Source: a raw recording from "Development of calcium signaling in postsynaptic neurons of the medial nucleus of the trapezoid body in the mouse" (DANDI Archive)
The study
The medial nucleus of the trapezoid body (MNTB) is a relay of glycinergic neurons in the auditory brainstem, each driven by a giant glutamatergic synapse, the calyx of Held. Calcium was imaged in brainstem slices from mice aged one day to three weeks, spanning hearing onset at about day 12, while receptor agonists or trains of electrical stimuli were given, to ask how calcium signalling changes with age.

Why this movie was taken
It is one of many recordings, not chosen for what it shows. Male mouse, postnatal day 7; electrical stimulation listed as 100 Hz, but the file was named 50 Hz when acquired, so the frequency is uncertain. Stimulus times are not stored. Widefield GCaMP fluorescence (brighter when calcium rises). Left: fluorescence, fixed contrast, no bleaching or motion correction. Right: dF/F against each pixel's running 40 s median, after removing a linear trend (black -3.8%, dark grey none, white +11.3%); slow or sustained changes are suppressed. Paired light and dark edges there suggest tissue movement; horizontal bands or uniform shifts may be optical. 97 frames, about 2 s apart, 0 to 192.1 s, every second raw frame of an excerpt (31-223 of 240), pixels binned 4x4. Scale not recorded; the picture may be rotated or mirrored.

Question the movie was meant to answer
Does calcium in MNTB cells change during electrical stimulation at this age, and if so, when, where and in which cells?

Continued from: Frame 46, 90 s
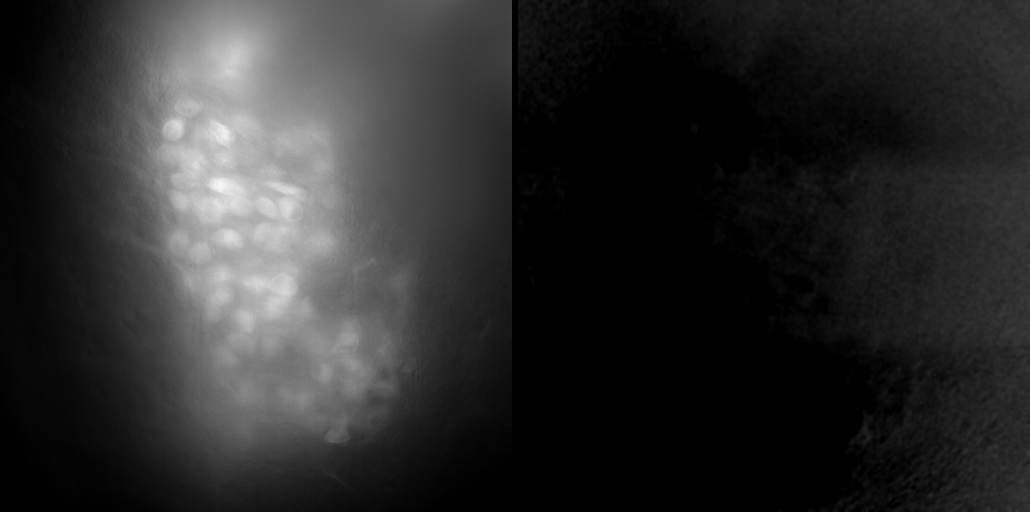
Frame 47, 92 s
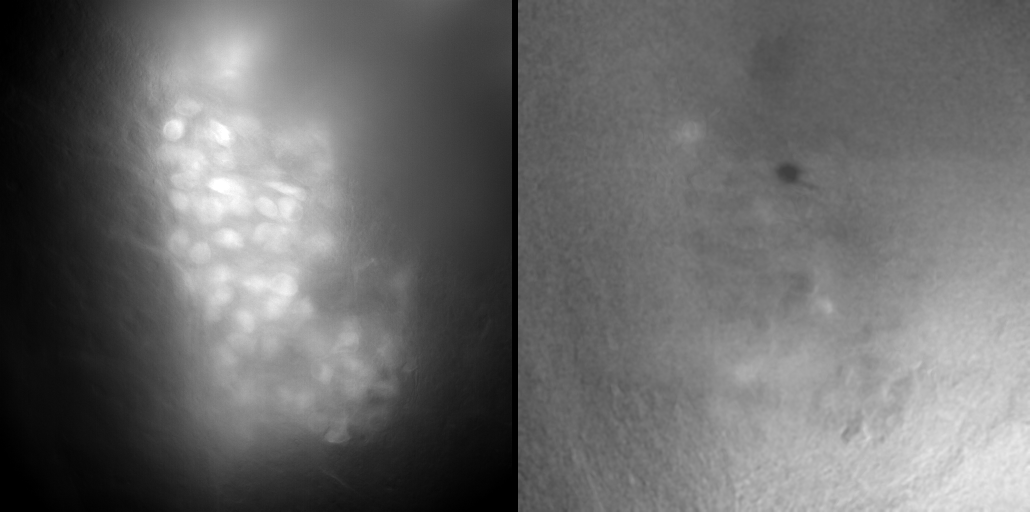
The MNTB now brightens as a whole, and this is the first change that looks like a response to stimulation. Within one two-second step the nucleus rises about 8% above its 90 s level, well past any level it held earlier, and most steeply at its lower end. A train reaching many calyces would do this, with glutamate opening AMPA and NMDA receptors and spikes opening voltage-gated channels, and out-of-focus cells, dendrites and axons adding the glow between somata. Cell-free tissue brightens too, so an increase in light probably contributes; the fluorescence before it was not dimmed, so this is no recovery from darkness.

A few cells differ from their neighbours. In the lower-middle nucleus one soma rises more than its surroundings, about 10% against 8%, while the slice has hardly moved. The upper-margin neuron is lighter in dF/F but rises no more than the tissue around it. One upper-middle neuron looks distinctly low, with a rounded soma and a thin process, yet its fluorescence climbs about 6%, as its surroundings do. It is therefore low only against its own baseline, probably because it is brighter elsewhere in the median window, and its calcium has not fallen.

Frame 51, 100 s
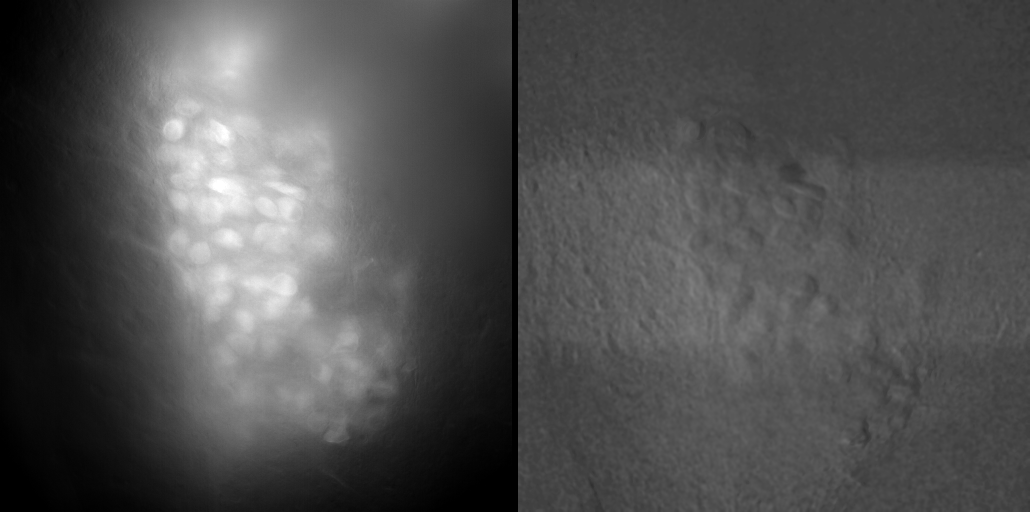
The nucleus reaches its brightest at 94 s and then declines, the course expected when a train loads MNTB neurons with calcium that pumps and exchangers then clear. Fluorescence peaks about 12% above its level before the rise and falls to about 7% by 100 s, quickly at first. All the resolved somata are brighter at 94 s, by roughly 7–17%, and the fast fall is larger in cells toward the lower end than toward the upper end, so recruitment, or light, is graded along the nucleus. In another recording that appears to show this same nucleus, cells brighten at the same time and return to baseline within about ten seconds, which favours an evoked response over chance.

One lower-middle neuron is the clearest single cell: its soma peaks near 16%, against about 12% in the tissue around it, then loses most of the difference by 100 s. The peak precedes the widespread paired edges at 96 s, so movement does not explain it. Softer, soma-sized patches toward the lower end behave similarly.

The remaining 7% fades much more slowly and spreads over cell-free tissue much as the raised light of 70–74 s did, so it is probably mostly optical.

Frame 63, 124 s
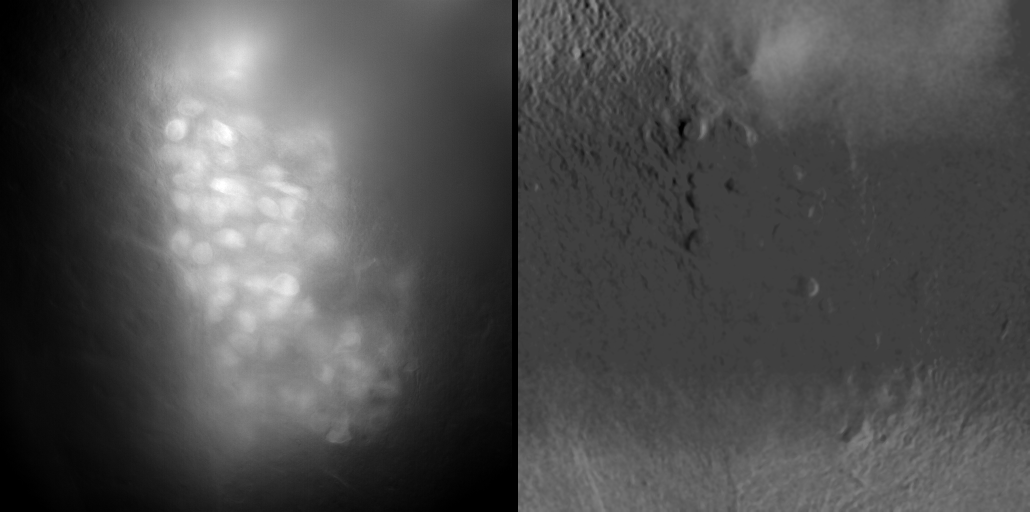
The MNTB neurons show no second shared calcium rise; they decline slowly while a few single cells begin to load. From 104 to 124 s the nucleus falls from about 7% to 5% above its level before the rise at 92 s. The running median removes this, so the central somata look level.

Several neurons go the other way. The upper-middle neuron that looked low at 92 s brightens steadily and by 124 s stands about 5% higher relative to its surroundings; its apparent return to its neighbours' level is really this rise. A neuron on the upper-margin cell's flank gains about 3% and a bright lower-middle neuron about 1%. Cell-by-cell gains of this kind could be slow calcium accumulation, perhaps from sustained firing or injured cells failing to clear calcium, or local focus drift.

That lower-middle neuron, a neighbour of the one that peaked at 94 s, carries a dark edge at 104–108 s and a light crescent with a dark opposite side at 124 s. The reversal, with similar pairing in the upper-margin neuron and others along its flank at 124 s, shows the slice moving sideways. It does not weaken the 94 s response, during which the slice barely moved.

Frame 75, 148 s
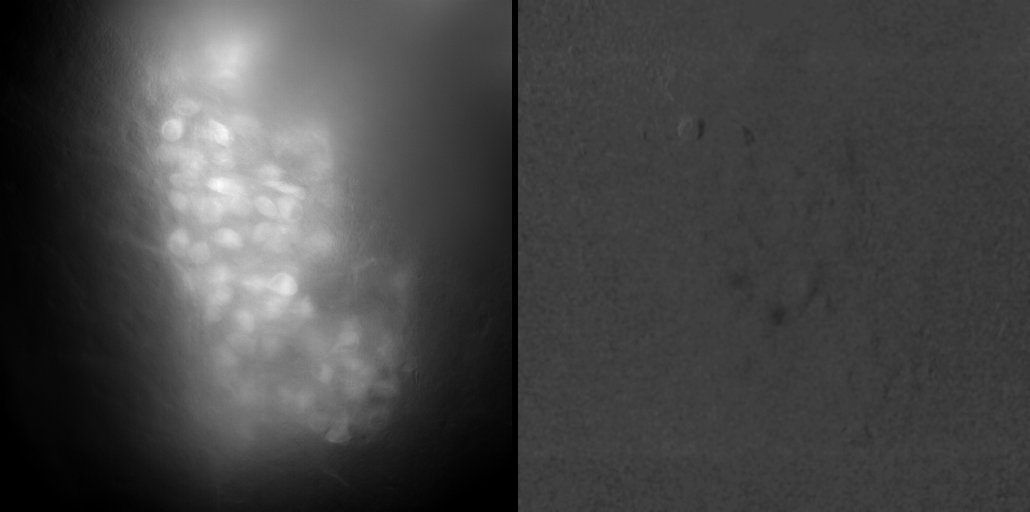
The MNTB neurons show no new group calcium rise, but single cells go on brightening. Between 124 and 148 s two lower-middle neurons and one on the upper-margin cell's flank each gain another 1–3% relative to their surroundings, while the upper-margin neuron loses about 2%. Slow calcium loading in individual cells would do this; focus drift could too.

The whole field steps down at 140 s, the nucleus by about 2% and the dark tissue beyond its lower end by about 4%, with little change above the nucleus. This pattern ignores cells, so it is a change of light. The upper and lower bands that flip between 124 and 136 s also cross cell-free tissue and are probably optical.

A few soft, soma-sized patches in the lower-middle nucleus look slightly below their median at 140 s, then fade through 144 and 148 s. Their fluorescence does not fall more than that of the tissue around them, so their calcium is not dropping; they are only low compared with other times in the window.

The upper-margin neuron reverses its light and dark sides between 124 and 148 s, and the lower-middle crescent gives way to a dark edge. Both indicate the slice drifting back, not calcium.

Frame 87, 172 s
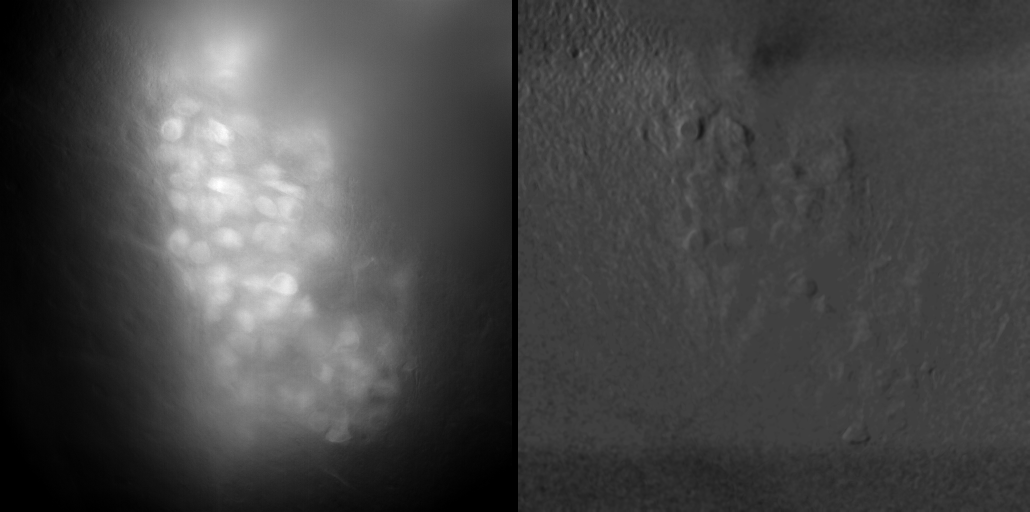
The MNTB neurons show no abrupt calcium rise that would mark recruited calyces; what changes over these 24 seconds is a slow brightening and the slice's position. The nucleus gains about 2%, together with cell-free tissue, so this is probably mostly light. The soft lower-middle patches that looked low at 140 s brighten a little more than their surroundings, by roughly 1–2%, so slow loading of those cells, or a focus drift, is possible.

The upper-margin neuron is lighter on one flank at 152–156 s, nearly matches its median at 160 s, then carries the opposite light-dark pairing at 164 s, strongest at 168 s and weaker by 172 s. Neighbouring somata and the cell-poor textured tissue beside the nucleus change with it, so the tissue is probably rocking back and forth, perhaps from perfusion, and not simply drifting back as I suggested at 148 s.

A bright neuron nearby has a light rim at 156 s and a dark patch with a light opposite edge at 168 s, again favouring movement over calcium entry or clearance. The nucleus looks lighter at 156 s, but so does the cell-free tissue beside it, within the same straight-edged band, so this is probably optical.

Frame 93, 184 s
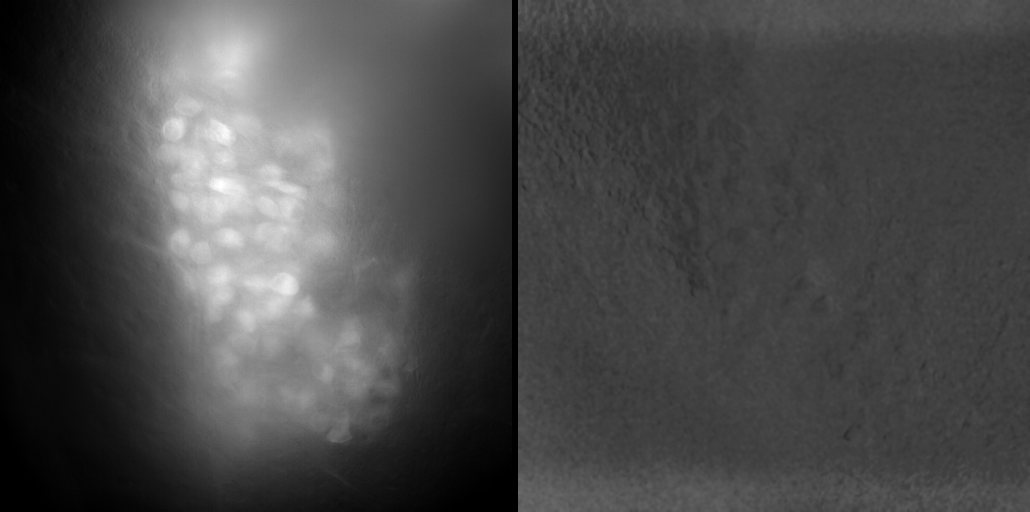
The MNTB neurons remain near resting calcium through 184 s, with no shared rise and decay to mark recruited calyces. The slice moves back from its displaced position within about two seconds: the upper-margin neuron's strong light-dark pairing at 172 s is almost gone at 174 s and only a faint dark trace remains at 176 s. A calcium signal cleared by pumps and reported by GCaMP would not reverse across cells and cell-poor tissue together so quickly, which supports the rocking I suggested at 172 s.

From 178 to 184 s, the nucleus's flank on that neuron's side slowly darkens along a streaked strip, while the cell-poor tissue beside it regains its relief. Falling calcium in fibres or neuropil is possible, but a slow drift of the nucleus's steep brightness edge is more likely. A bright lower-middle neuron looks marginally lighter at 182–184 s, too weakly to call calcium entry.

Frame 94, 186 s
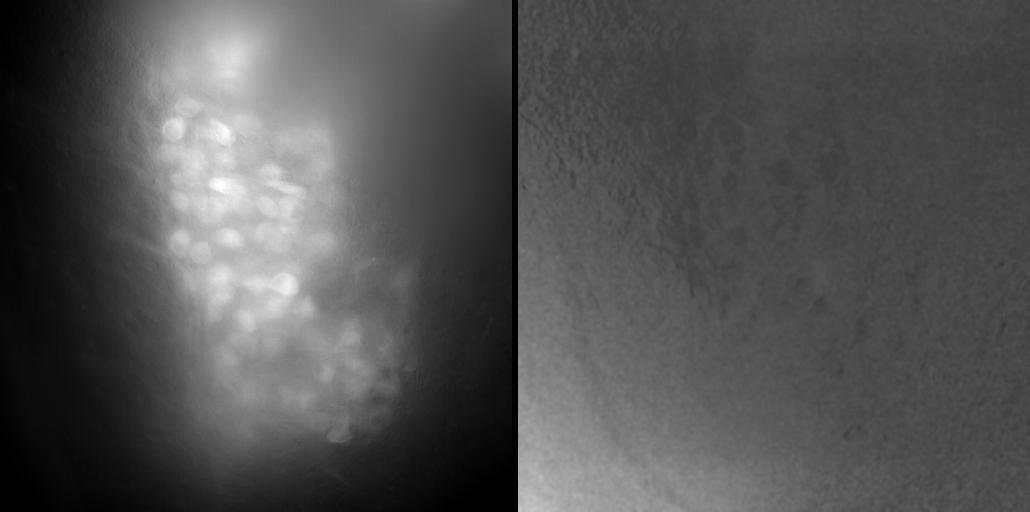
The MNTB neurons still show no calcium rise from recruited calyces. The brightening at 186 s begins within one two-second step and is strongest in the dark, cell-poor tissue beyond the lower end of the nucleus, fading smoothly toward and across the cells. It follows no somata or fibres, so a wave of calcium through neuropil or glia is unlikely; stray or uneven light fits better.

Several somata in the upper and middle nucleus now look like faint, rounded dark patches, some at the positions of the brightest neurons. Their fluorescence does not visibly fall. Extra background light would produce this without calcium clearance, because the same added light is a smaller fraction of a bright cell's signal than of dim tissue.

The streaked flank remains low and looks sharper mainly because its surroundings lighten, so this frame adds no support for falling calcium there. A weak synaptic response could be masked.

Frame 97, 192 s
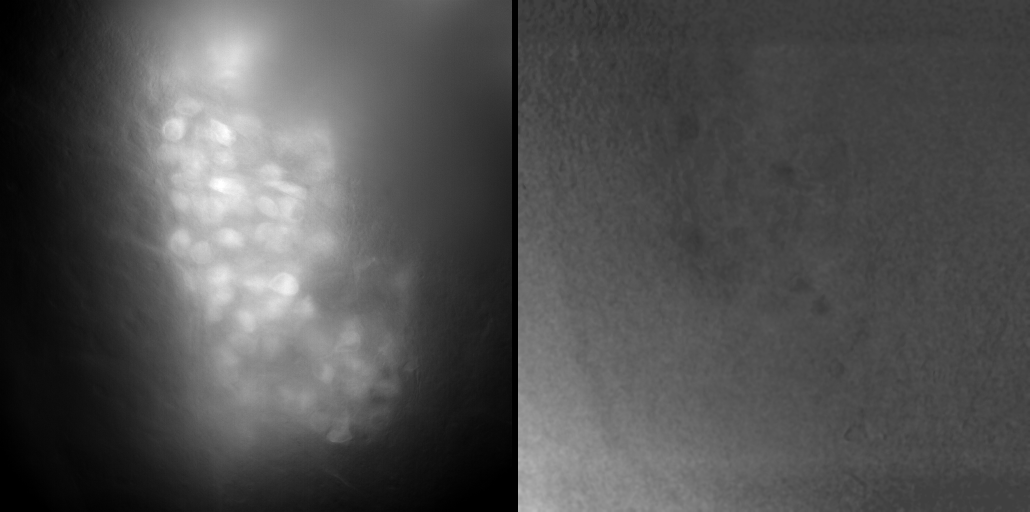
The MNTB neurons end the recording without a further calcium rise. Five somata look slightly low in dF/F between 188 and 192 s: the upper-margin neuron, another on the same flank, one in the upper middle and two in the lower middle. They fill cell bodies without paired light edges, so sideways movement fits poorly, but their fluorescence does not fall; it stays within about 0.2% of its 186 s level. These are the cells that had brightened most during the recording, and removing a linear trend makes a cell that has stopped brightening appear to sink. They have therefore plateaued at a higher level and are not clearing calcium.

The streaks along the nucleus's flank blur away by 192 s, supporting slice movement over falling calcium in fibres.

Across the movie, one shared event stands out: the nucleus brightened from 92 s, peaked at 94 s and lost its fast component by about 104 s, most strongly toward its lower end. Calyces driving calcium entry probably explain that fast part, with a change of light beneath it. Stimulus times are not stored, so the link to stimulation rests on this time course and on other recordings of the series rising at the same moment.

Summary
In this postnatal day 7 MNTB, each principal neuron normally receives a calyx of Held. Glutamate from it should depolarise the cell and admit calcium through NMDA receptors and voltage-gated channels, before pumps, exchangers and stores clear it. The movie shows one shared event of that kind. Somata stay near rest until 66 s, and all tissue dims at 68 and 78 s and is too bright at 70–74 s, most likely through changing light. Fluorescence is steady from 80 to 88 s. From 92 s the whole nucleus brightens, peaking at 94 s about 12% above its earlier level and falling to about 7% by 100–104 s; the fast part is strongest toward the lower end. The slower remainder spreads over cell-free tissue as the earlier light change did. The apparent darkening at 86–90 s is only a running median raised by this brightening. Separately, about five neurons brighten slowly and keep their gain: the upper-margin cell between 52 and 76 s, the others after 100 s.

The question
Probably yes. Calcium appears to rise across the nucleus between 90 and 94 s and to clear over roughly ten seconds. All the somata that can be resolved brighten, by about 7–17%, and one lower-middle neuron clearly exceeds its surroundings (16% against 12%). Stimulus times are not stored, but three other recordings of the series also rise at 92–96 s, one apparently of this same nucleus, which makes an evoked response likely. The amount per cell is uncertain. Widefield haze mixes cells, neuropil and cell-free tissue, and a change of light overlaps the rise, so neither the size of the calcium signal nor a count of responding neurons is secure. Nothing similar occurs elsewhere in the recording, although the dimming at 68 and 78 s could hide a modest response.

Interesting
First, a few neurons brighten slowly and stay bright while their neighbours do not: the upper-margin cell gains about 7% on its surroundings between 52 and 76 s, and four others 3–6% between 100 and 160 s. This could be calcium loading from failing clearance. In slices of neonatal cortex, injured neurons filled with GCaMP signal accumulate and do not join evoked activity (PMC11232372). Here the upper-margin cell adds nothing beyond its surroundings at 92–94 s, which would fit. Confidence is low to moderate, because focus drift could do the same. Motion-corrected z-stacks with a viability dye and a calcium-insensitive red marker would test it.

Second, the fast response is graded along the nucleus, falling about 7% between 94 and 104 s in cells at the lower end and about 3% at the upper end. Recruitment might follow the path of the stimulated axons, or excitability might vary along the nucleus. Confidence is low, because light was uneven and some glow is out of focus. Moving the electrode, logging stimuli and imaging confocally would separate these.

Third, the response is followed by a raised level for tens of seconds. Most of it looks optical, but slow calcium clearance in immature neurons may add to it. Confidence is low. Repeating the train with a steady, monitored lamp and with glutamate receptor blockers or tetrodotoxin would show how much is neuronal.

